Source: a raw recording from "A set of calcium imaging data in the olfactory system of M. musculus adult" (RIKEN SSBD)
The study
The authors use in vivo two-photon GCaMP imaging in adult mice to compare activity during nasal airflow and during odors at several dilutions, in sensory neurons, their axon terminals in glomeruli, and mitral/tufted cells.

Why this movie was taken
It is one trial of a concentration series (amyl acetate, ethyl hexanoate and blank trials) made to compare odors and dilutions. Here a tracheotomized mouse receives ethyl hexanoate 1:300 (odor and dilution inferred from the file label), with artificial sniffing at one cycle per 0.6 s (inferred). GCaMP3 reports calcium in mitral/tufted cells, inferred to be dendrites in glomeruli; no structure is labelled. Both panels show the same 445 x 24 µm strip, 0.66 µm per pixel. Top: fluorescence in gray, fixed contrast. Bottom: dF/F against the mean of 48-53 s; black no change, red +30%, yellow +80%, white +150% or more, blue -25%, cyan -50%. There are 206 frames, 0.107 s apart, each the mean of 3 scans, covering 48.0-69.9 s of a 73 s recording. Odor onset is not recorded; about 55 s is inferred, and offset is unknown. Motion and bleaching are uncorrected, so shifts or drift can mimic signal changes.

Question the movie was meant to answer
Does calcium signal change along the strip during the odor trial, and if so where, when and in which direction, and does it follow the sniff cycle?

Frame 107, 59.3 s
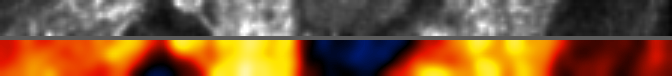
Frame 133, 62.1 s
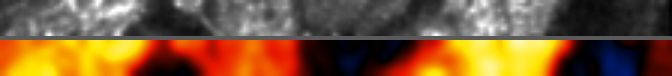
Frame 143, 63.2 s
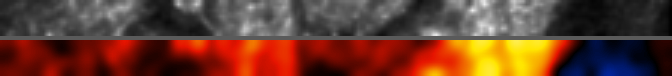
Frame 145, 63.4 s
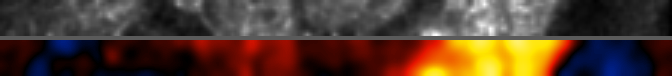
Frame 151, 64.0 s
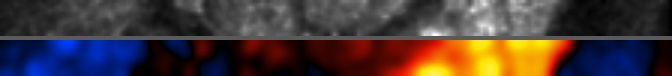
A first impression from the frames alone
Off-type surge near odor offset that breaks the end glomerulus's sniff phase. Seen: the end glomerulus has lows near 40% about every 0.6 s up to 61.6 s. Where the next low is expected, at 62.1-62.3 s, it rises to 70-75% over its whole area and then collapses within about a second. The third glomerulus and bright spot rise with it, while the inner neighbour is in a trough and the far end drops below baseline. Inference: delivery probably ends just before this. Release from inhibition, relief of receptor block or saturation as concentration falls, or a changed sniff or airflow phase at valve switching could cause it. Opposite behaviour in adjacent glomeruli argues against a common movement.

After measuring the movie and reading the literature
Odor-off surge returns at a glomerulus's clean-air phase
In one trial, about a second after a strong odor was apparently switched off, one glomerulus in the mouse olfactory bulb flared once more, half a sniff out of step with its odor rhythm and at the phase it shows in clean air, and then fell below its starting level.

No repeat trial, valve, pressure or odor trace exists, so the cause is untested; the exact event was seen once, in 1 of 5 movies.

That surge is real. For six seconds of ethyl hexanoate 1:300 the end glomerulus rises and falls with each 0.6 s sniff. Then, when a trough is due, it climbs to 131% at 62.2 s from peaks near 95%, before collapsing to about 30% below baseline. The excess is 15 SD of the fit; ten overlapping sham offsets give at most +17 points against +84. It fills the glomerulus without image movement and with under 1% clipped pixels. Averaging three scans per frame cannot create a six-frame rise.

Two parts of the original description need correcting. The inner neighbor's trough is not a reaction: it was in antiphase throughout the odor and continues without a break. The far end drops because a delivery-related response stops near 61.2 s, as in the blank. That dates valve closure about one second before the surge.

A half-cycle sniff reset is not supported. The blank's sites keep phase across the switch, and in this trial the inner rhythm runs on, though center is off by 0.1 cycle for one window.

The phase has a simple background. In clean air, in 5 of 5 trials, this glomerulus peaks nearly half a cycle from center; odor brings it into step in 2 of 2 ethyl hexanoate trials. Odor peaks fall at 0.09 cycle, clean-air peaks at 0.50 and the surge at 0.51. One event could match by chance, about 1 in 5. The spot and third glomerulus peak at nearly the same moment without that clean-air phase. The spot stays reversed for seconds in 2 of 2 ethyl hexanoate trials; residual odor acting between inhalations could do this (inference).

Dose gives a partial clue. Excited sites exceeding their late-odor maximum after offset number 4 of 8 at high dose, 1 of 9 at low dose and 0 of 2 in the blank. Relief from a high-dose limit is my leading explanation, at about 40%. Against it, the end glomerulus shows no such limit (145 against 151% at onset, 91 against 70% later), and the third glomerulus shows it mainly at onset (93 against 197%).

Offset and decrement responses are known in the bulb (PMC13066794, PMC3578271, PMC6397952), and weaker M/T output at high dose is common (PMC11908152). What remains new is the surge's clean-air phase. The probable source paper (Iwata et al. 2017) could not be read. The decisive test is repeated trials with valve closure shifted across the sniff, nasal pressure and odor recorded, and axon terminals compared with mitral/tufted dendrites.

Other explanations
1. Residual odor acting between inhalations: clean air washes the nose during inhalation, and odor desorbing from mucosa or tubing acts in the pause (untested). For: the spot moves from +0.13 and +0.05 cycle in odor to about half a cycle away after offset in 2 of 2 ehx trials, for several seconds; end, spot and third peak together near 62.2 s in 1 trial. Against: in 1:300 the spot's phase drifts before offset; no such flip of the third glomerulus just after amyl acetate offset. About 30%, and could act together with the main explanation.

2. Changed or extra sniff, or a valve pressure jolt. Against: the blank keeps phases within a few hundredths of a cycle for the sites compared; in ehx 1:300 the inner peaks run on. Center is off by about 0.1 cycle in one window, and no pressure trace exists. About 8%.

3. Release from or rebound after inhibition without any change in receptor drive. For: suppressed sites rise after offset (center +26 and +48 in the ehx trials; end +38 in both amyl acetate trials). Against: the surging end glomerulus was excited, not suppressed. About 15%.

4. Motion, focus, bleaching, clipping or averaging. Against: no shift, at most 0.8% clipped, the event spans many frames and is local. Under 3%. Remainder: unknown.

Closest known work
Nearest opened: PMC13066794 (passages), mouse bulb and locust, OFF responses anticorrelated with ON responses. Same: activity at odor offset. Differs: here a site already excited by the odor surges; the paper says concentration dependence is untested. Left as new: the timing of the surge at the glomerulus's own clean-air phase, in one event.

Also opened (passages):
- PMC3578271: juxtaglomerular cells with OFF calcium transients. Differs: single cells, no sniff-phase change described in the passages.
- PMC6397952: M/T cells selective for concentration decrements. Differs: spikes, twofold steps.
- PMC11908152: nearly half of M/T glomeruli respond less at higher dose, explained by inhibition. A possible mechanism; no offset surge in the passages.
- PMC4672005: adaptation and concentration change M/T timing alike; no offset surge in the passages.
- PMC6597857: clean-air inhalation can suppress some M/T cells, as the end glomerulus's reversed clean-air phase might suggest; no odor-off phase switch in the passages.
- PMC8059884: diverse glutamate dynamics; used to find the likely source citation.

Not opened: Iwata et al. 2017 (unavailable).

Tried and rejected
- Common movement: registration shows essentially none. Clipping: at most 0.8% of end pixels.
- Half-cycle sniff reset: rejected from the inner, center and blank clocks.
- "Adjacent glomeruli move oppositely" as a sign of the surge: rejected.
- Each glomerulus simply returning to its clean-air phase: fits the end, fails for spot and third.
- Off-surge strictly limited to high dose: rejected; 1 of 9 low-dose sites (aa 1:900 inner) also exceeds its earlier maximum.
- A high-dose limit in the end glomerulus itself: not found.
- My earlier figure of 110-120% for the third glomerulus in aa 1:100 is replaced by the measured onset maximum, 93%.
- First-pass phases with a free frequency per trial were repeated with a frequency fitted on pre- and post-odor traces; periods agree at about 0.601 s. Windowed phases across the offset step are unreliable, so plain peak times were added.
- Projection and excerpting: each frame averages 3 scans (0.107 s against a 0.6 s cycle), which blurs but cannot create a six-frame rise. Only one strip and plane is seen, and the last 3 s of the recording are missing.

